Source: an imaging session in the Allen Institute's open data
# Inhibition in the visual cortex of a mouse that seems to doze

Forty-two minutes into an hour of watching drifting stripes, a mouse's visual cortex began to do something the stripes alone did not explain. About one inhibitory neuron in eight surged into activity, stayed high for some twelve seconds and fell back. The same cells did it again and again, roughly once a minute. Each time, the mouse kept still and slow fluctuations grew in the surrounding inhibitory fibres. The episodes look like brief lapses toward sleep, yet the cortex kept reporting which way the stripes moved.

The stripes held a surprise of their own. Strong visual input might be expected to recruit inhibition. Here it turned most inhibitory cells down, and fast motion turned down more than four in five.

## The circuit and the experiment

Inhibitory interneurons control when cortical excitatory cells can fire. Other work divides them into a few families. Parvalbumin (PV) cells inhibit cell bodies. Somatostatin (SST) cells inhibit dendrites and other interneurons. VIP cells mainly inhibit SST cells, and so can release the cortex from inhibition. Neurogliaform cells spread slow inhibition through the upper layers.

In this adult female mouse, inhibitory neurons of every family carried the calcium indicator jGCaMP8s. Two-photon imaging followed 565 of them in primary visual cortex for 63 minutes. They lay in eight planes, each 400 µm wide, at nominal depths of 40 to 315 µm. The indicator also filled the neuropil, the mesh of inhibitory axons and dendrites between the cell bodies. Activity is given below as a percentage of baseline fluorescence. No cell's family is known, so every assignment to a family is a guess.

The head-fixed mouse had no task. It saw 1,091 gratings, each drifting for two seconds in one of eight directions, with a second of grey between them and an occasional blank trial. Two blocks varied contrast from 5 to 80% at a drift rate of one cycle per second (1 Hz). Two varied drift rate from 1 to 15 Hz at 80% contrast. Six minutes of grey screen divided the hour. The logged stimulus times ran 20 seconds early and were corrected, and the contrast, rate and direction of each trial were inferred from its condition number and the cells' responses.

The mouse moved its running wheel only 5% of the time, and visual responses below come from still trials unless stated. No pupil, eye or EEG record was available.

## A stable set of cells surges in stillness

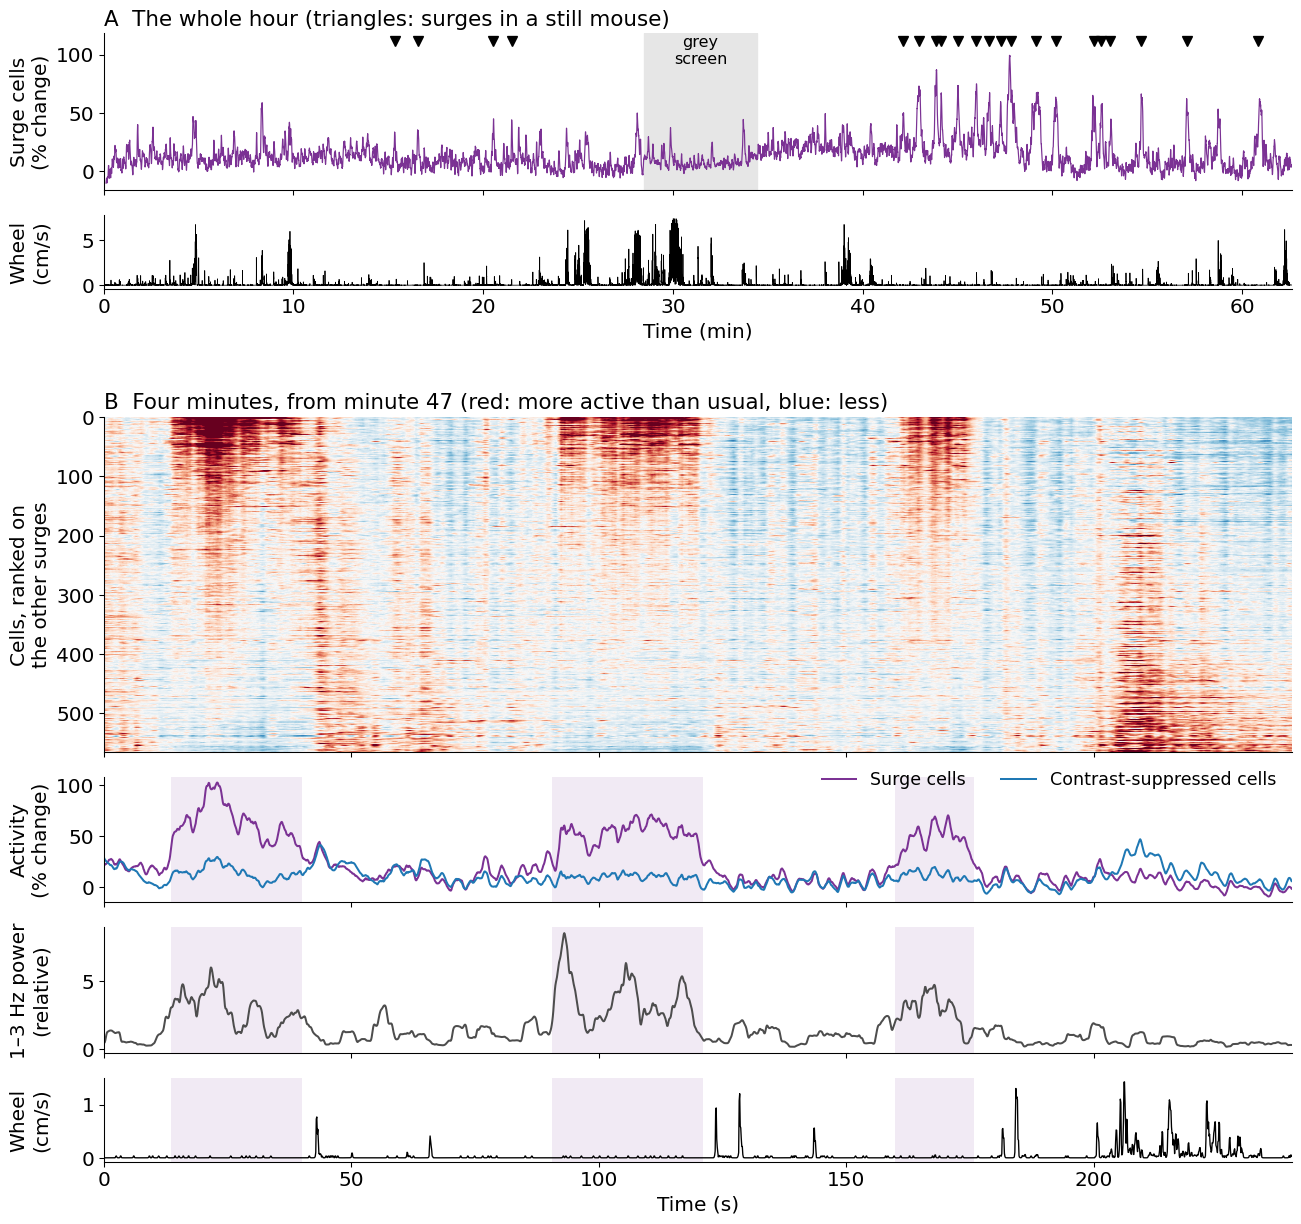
Seventeen surges, give or take a few depending on the threshold, filled 19% of the last 21 minutes (panel A, where peaks that came with movement are left unmarked). They lasted 5 to 31 seconds, with a median of 12. Their starts were a median of 53 seconds apart, but irregularly so, with gaps from 19 to 217 seconds. Four brief forerunners appeared between minutes 15 and 22. All fell within grating blocks, so the stripes may help to set them off.

Sixty-six cells, 12% of the population, rose by more than one standard deviation of their own activity, a median gain of 32%. At randomly shifted times, at most one cell did so. These "surge cells" are the strong end of a continuum: 330 cells rose reliably to some degree, while 126 fell. Each cell kept its part. The pattern across cells in the first eight surges correlated at 0.92 with that in the last nine, and the forerunners already showed it (0.79). Surge cells lay at every depth, making up 8 to 21% of each plane, and were scattered among the others without clustering.

The network around them changed state too (panel B, surges shaded). Neuropil fluctuations at 1 to 3 Hz grew in all 17 episodes, to 2.7 times their power in neighbouring still periods. The neuropil includes the surge cells' own fibres, but cell bodies that took no part also showed a 1.6-fold rise.

The mouse fidgeted less. During surges the wheel twitched at under half the expected rate, and only near their ends. From three seconds before each surge until its last four seconds there was no twitch, where chance predicts 11 in all. Ten surges ended within four seconds of a twitch, against six expected, which only hints that a small arousal ends them.

Optical artefacts explain this poorly. The surge cells' raw fluorescence rose about three times as much as that of the neuropil around them. Cells that slowly brightened over the hour joined as often as cells that dimmed, which argues against a shift of focus. The surges also kept their size once the average grating response was removed.

The likeliest cause is a drop in arousal. Head-fixed mice often fall asleep during imaging (Turner and colleagues, 2020). Within non-REM sleep, arousability waxes and wanes about every 50 seconds (Lecci and colleagues, 2017), though the surges are too irregular to be tied to that rhythm. PV cells in sensorimotor cortex increase their activity over episodes of slow-wave sleep (Niethard and colleagues, 2021). In visual cortex, a PV subtype expressing the gene Tac1 is especially active in still, synchronized states, as are some SST cells (Bugeon and colleagues, 2022). A reasonable guess is that many surge cells are PV cells, driven by synchronized volleys of excitation as arousal signals ebb. They are unlikely all to be, since they were common in the uppermost plane, where PV cells should be scarce.

Two things limit that reading. Without EEG or pupil, sleep cannot be told from drowsiness or another quiet waking state. And these cells are not dedicated to rest: 74% of them also rose during bouts of movement, though more weakly than in surges.

## Vision weakens during surges but continues

A dozing mouse might simply shut its eyes. This one evidently kept receiving a patterned image. The population's activity identified the direction of motion on 30 of 40 surge trials (75%), where guessing gives 12.5%. On still trials between surges the figure was 89%. Both figures use gratings of at least 20% contrast and at most 4 Hz, read out with a code learned from earlier in the hour. With so few episodes, the drop in accuracy is uncertain, but the survival of the signal is clear.

Responses did shrink. The cells that strong gratings normally excite rose by 10% during surges and 16% between them. The suppression caused by fast gratings, described below, shrank from 10% to 4%, though that rests on only 17 surge trials.

Surges therefore come with weaker visual responses, while the code for direction stays largely intact. Weaker transmission through a drowsy thalamus could do this, as could inhibition from the surge cells themselves. Partly lowered eyelids cannot be excluded.

## Contrast suppresses most cells and drives a deeper minority

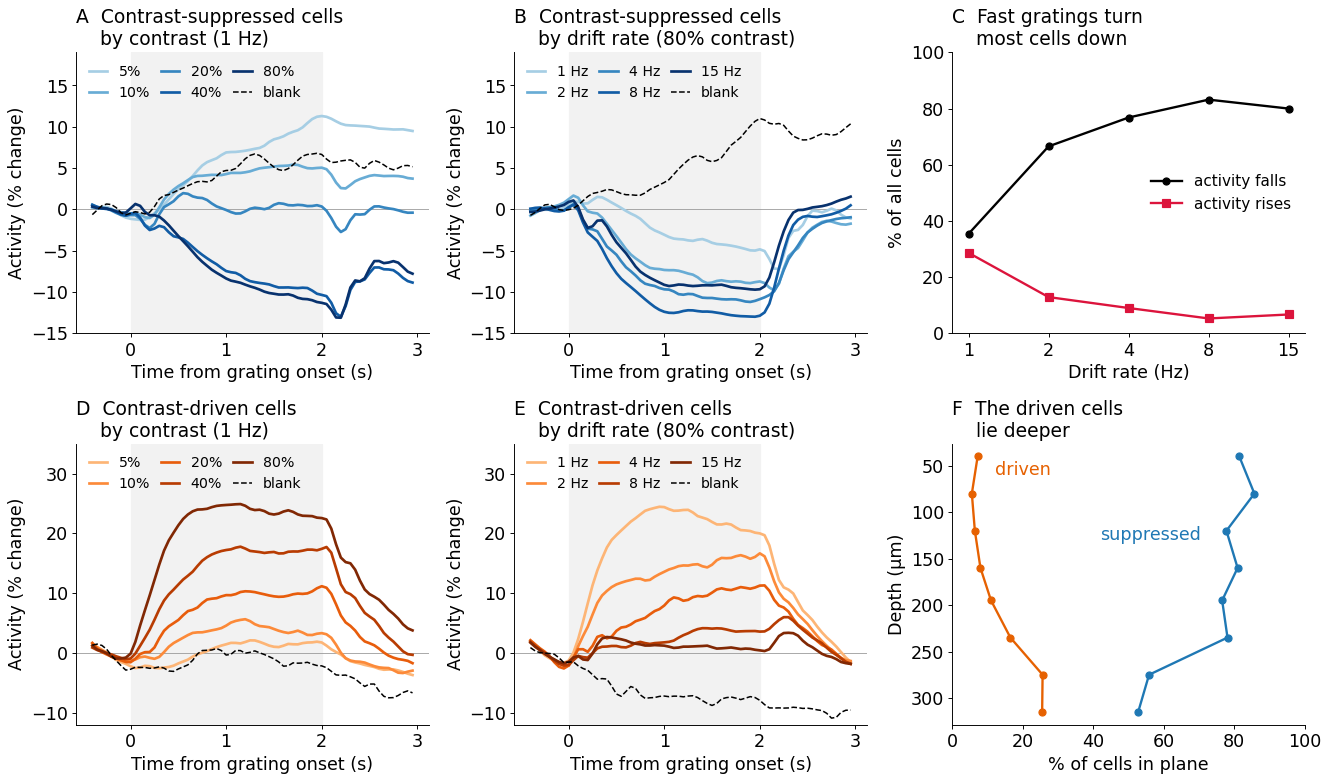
As contrast rose, the responses of 418 cells (74%) fell and those of 74 cells (13%) grew. The contrast-suppressed cells went from a 7% rise at the lowest contrast to a 9% fall at the highest (panel A). The contrast-driven cells went from 1% to 24% (panel D). Each cell's dependence on contrast repeated in two blocks half an hour apart (correlation 0.90). The surge cells cut across this division: 43 were contrast-suppressed and nine were contrast-driven.

Driven cells made up 7% of the population down to 160 µm and 26% at 275 to 315 µm (panel F). They were also more often selective. With strong, slow gratings, 74% of them distinguished among directions, against 37% of suppressed cells.

Group membership mattered more than position for which cells fluctuated together from trial to trial. Leaving surges and surge cells aside, the responses of two suppressed cells correlated at 0.20 on average, those of two driven cells at 0.23, and those of a mixed pair at only 0.06. With the neuropil fully subtracted, the values were 0.12, 0.17 and zero. Distance did little. Across planes, correlation fell from 0.16 for cells within 50 µm of each other horizontally to 0.14 beyond 300 µm. Vertically it fell from 0.17 within a plane to 0.14 across 200 µm or more. The groups behave as intermingled networks, each probably sharing input across the whole imaged volume.

The split resembles the known opposition between VIP cells, which prefer low contrast, and SST cells, which prefer high contrast (Millman and colleagues, 2020). The driven cells are plausibly rich in SST cells. But three quarters of the imaged interneurons is far too many to be VIP cells alone. In this quiet mouse, suppression by strong gratings probably extends across several families.

## Faint gratings act much like a blank, except in one direction

Two thirds of all cells rose during 5% gratings, which looks like great sensitivity. Yet activity also rose when no grating came. The population gained 6% with the faintest grating and 4% on the 14 blank trials in those blocks, a difference within chance, though so few blanks could hide a small response. Much of the apparent response is probably recovery from suppression by earlier gratings. The long grey period agrees. With the mouse still, suppressed cells sat 29% above baseline there, against 13% in the flanking minutes of gratings, although the mouse was also more restless in that period overall.

One direction stood out. At 5 to 10% contrast, 214 cells distinguished among directions, and 122 of them preferred the same one. The suppressed group rose by 12% for that direction, 5% for the other seven and 5% for blanks. The preference held up on separate trials: cells that favoured this direction in either block responded at least twice as strongly to it as to the others in the other block.

VIP cells are known to share a preference for faint front-to-back motion, most strongly during running (Millman and colleagues, 2020). If the inferred direction labels are right, the favoured direction here lies 45° from front-to-back. A shared, direction-biased excitation probably reaches these cells even at rest, and is masked once contrast recruits suppression.

## Fast motion turns down four cells in five

Speeding up a strong grating deepened the suppression (panels B, C and E above). At 1 Hz, 35% of cells fell below their level just before the grating and 29% rose. That count depends on recent history: the same grating lowered 62% in the contrast blocks, where cells started from a higher level. At 8 Hz, 83% fell and only 5% rose, and 15 Hz gave nearly the same result. In the two uppermost planes, 8 Hz gratings suppressed 155 of 161 cells. Activity fell halfway in about 0.4 seconds, stayed low, and recovered halfway within about 0.2 seconds of the grating's end.

The effect belongs to the cells themselves. With the surrounding neuropil signal subtracted in full, 73% were still suppressed, and 68% were suppressed when compared with blank trials. Nor was the stimulus too fast to see. Direction could still be read from the population on 42% of 8 Hz trials, against 69% at 1 Hz.

This result strains the simplest circuit account, in which the driven cells inhibit the suppressed ones. That account fits contrast, where one group rises as the other falls. With speed, both fall together. The driven cells' response dropped from 22% at 1 Hz to 3% at 8 Hz, although measured against blank trials about a third of it remained. Meanwhile the suppressed cells' fall deepened from 3% to 12%. Suppression was deepest when its supposed source was weak.

Something else probably contributes. One guess is that fast, large gratings reduce the firing of upper-layer excitatory cells, so that interneurons lose their common drive. Another is inhibition from speed-preferring cells below the imaged volume. Of the 30 cells that 8 Hz gratings did excite, 28 lay at 160 µm or deeper. Excitatory cells were not recorded, so the question stays open.

## Slow gratings leave the network ringing

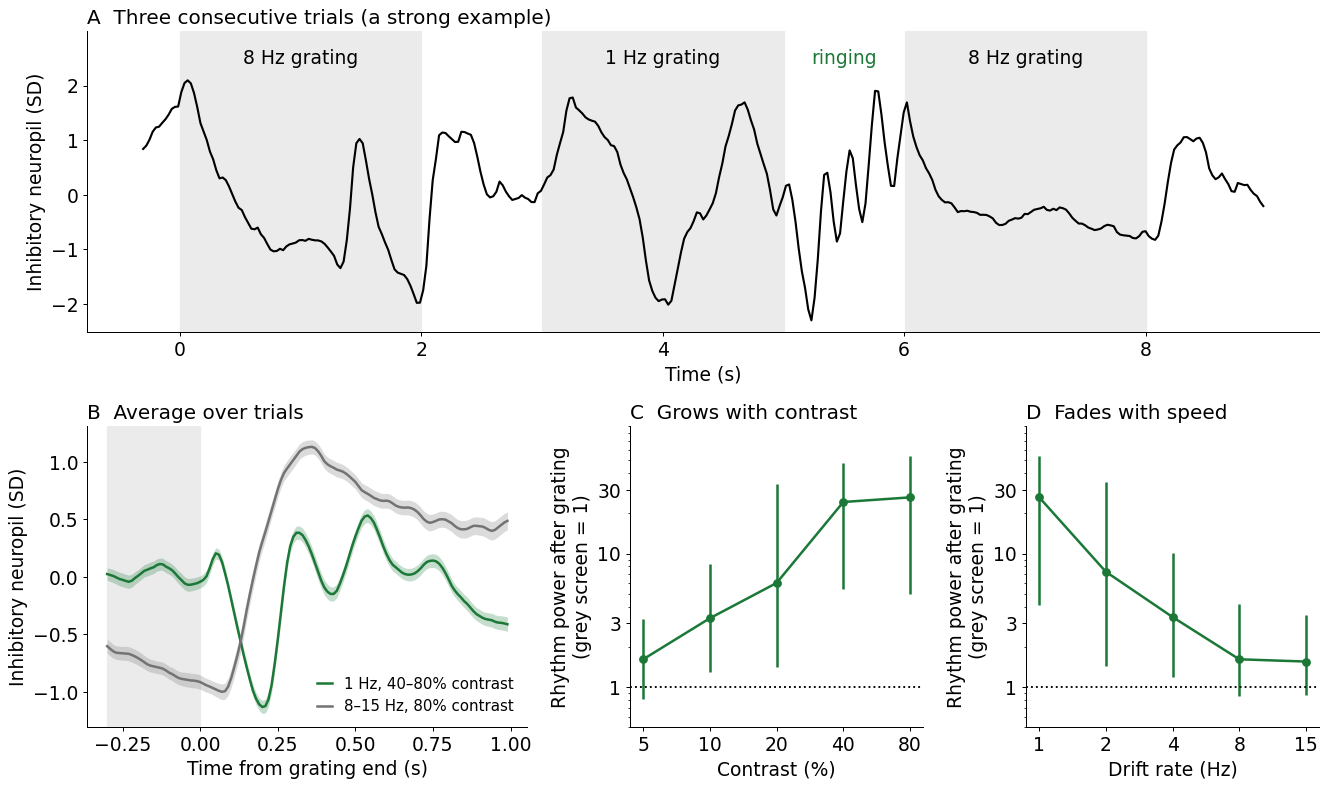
When a strong 1 Hz grating vanished, the inhibitory network dipped sharply and then often oscillated at about 4.4 Hz (panels A and B). The neuropil shows this best, because four pairs of planes were scanned in turn and together sample it 38 times a second. The first trough came about 0.2 seconds after the grating ended, followed by peaks near 0.31, 0.54 and 0.75 seconds. The dip appeared on 87% of 275 trials and in all eight planes, within about 20 milliseconds of one another. It was reliable in 78% of cell bodies, or 48% with the neuropil fully subtracted. Ringing outlasted it on about six trials in ten.

The rhythm depended steeply on the stimulus (panels C and D show medians and the middle half of trials). Relative to the long grey period, its power, first dip included, was 1.6 times as high after 5% contrast, 6 times after 20% and 26 times after 80%. The later cycles alone reached about 9 times the grey level after 80%. Speed removed both dip and ringing. Power was 26 times the grey level after a 1 Hz grating, 7 times after 2 Hz and only 1.6 times after 8 Hz. Fast gratings ended with a single smooth rebound.

A similar rhythm, near 4.6 Hz, often ran during gratings of 1, 2 and 4 Hz as well, though not during faster ones. It was thus no copy of the drift rate. Movement largely abolished the ringing: on 20 strong, slow trials in which the mouse moved, power after the grating was about a ninth of that on still trials. That argues against shaking of the brain as its source. It also differs from the surges, which raised 1 to 3 Hz power 2.7-fold but power in this band only 1.2-fold.

Other work describes an alpha-like rhythm of 3 to 5 Hz in mouse visual cortex and ties it to the loop between cortex and thalamus (Nestvogel and McCormick, 2022). This is probably the same rhythm, seen through inhibitory cells. As a guess, strong drive, and above all its abrupt loss, tips that loop into cycles of silence and rebound. Fast gratings, if they have already quieted the upper layers, would leave little drive to lose.

## A twitch reaches most cells, but they recover at different rates

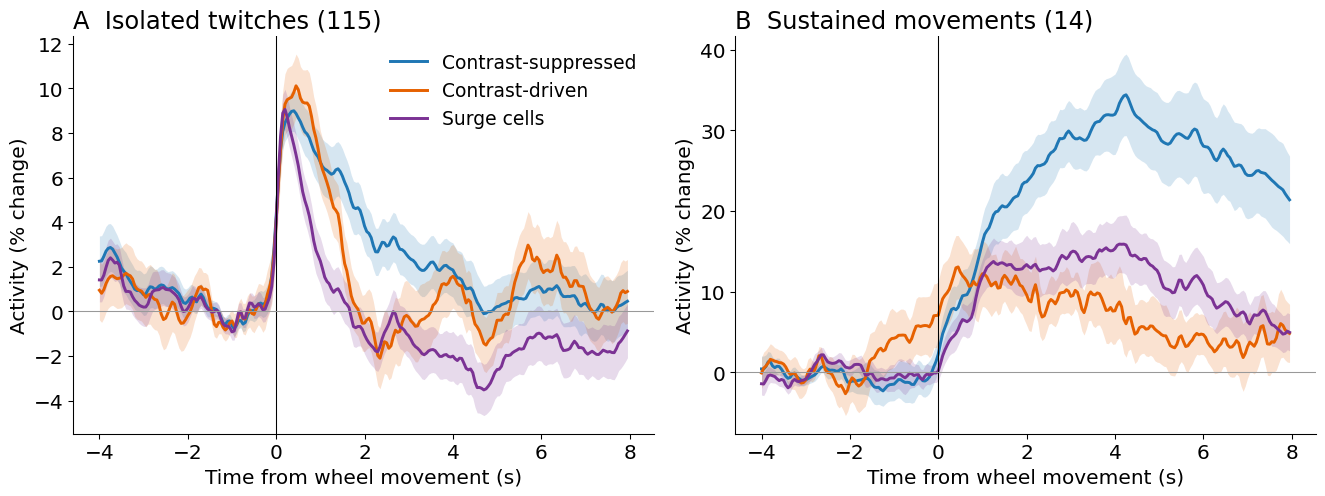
Even tiny movements were accompanied by activity across the population. Across 115 isolated twitches, which rocked the wheel by a median of only about 2 mm, 81% of cells rose and about 1% fell. With the neuropil fully subtracted, 59% still rose. The average jump was 9%, about as large as the fall caused by an 8 Hz grating.

The cells gave little warning. Activity was flat from two seconds to 0.3 seconds before a twitch, and reached half its peak within a tenth of a second of the wheel's movement (panel A). The groups started together and then parted. Surge cells fell back to half their peak in about 0.7 seconds, the remaining driven cells in 1.3 seconds and the remaining suppressed cells in 2 seconds, though the last two differ only marginally. The surge cells' later undershoot came mostly from twitches close to a surge.

Longer movements separated the groups more clearly. In 14 of them, the suppressed cells kept climbing for four seconds to about 35%, while driven cells went no higher than about 12% and surge cells about 15% (panel B). Driven cells may have crept up a second or so beforehand, but these movements are too few to be sure.

The time courses suggest two signals. A fast, shared input seems to arrive with the movement and reach all three groups. A slower one, perhaps acetylcholine or noradrenaline, may sustain the very cells that strong gratings suppress. Brain motion could contribute to the first instant, but would not readily produce a rise in so many cells with a decay that differs between groups.

## What the session adds up to

In this one mouse, the amount of inhibitory activity in the upper layers was no simple measure of visual drive. Most interneurons were busiest with an empty or faint screen and a stirring animal. Strong, slow patterns shifted activity to a deeper, more selective minority and set the network ringing. Fast patterns quieted four cells in five. Late in the hour a third, overlapping set of cells surged for seconds at a time.

A motionless mouse thus seems to have passed between at least two cortical states, each with its own pattern of inhibitory activity. The most direct tests of the guesses made here would be to identify the surge cells by their genes, and to record EEG and pupil while they surge.

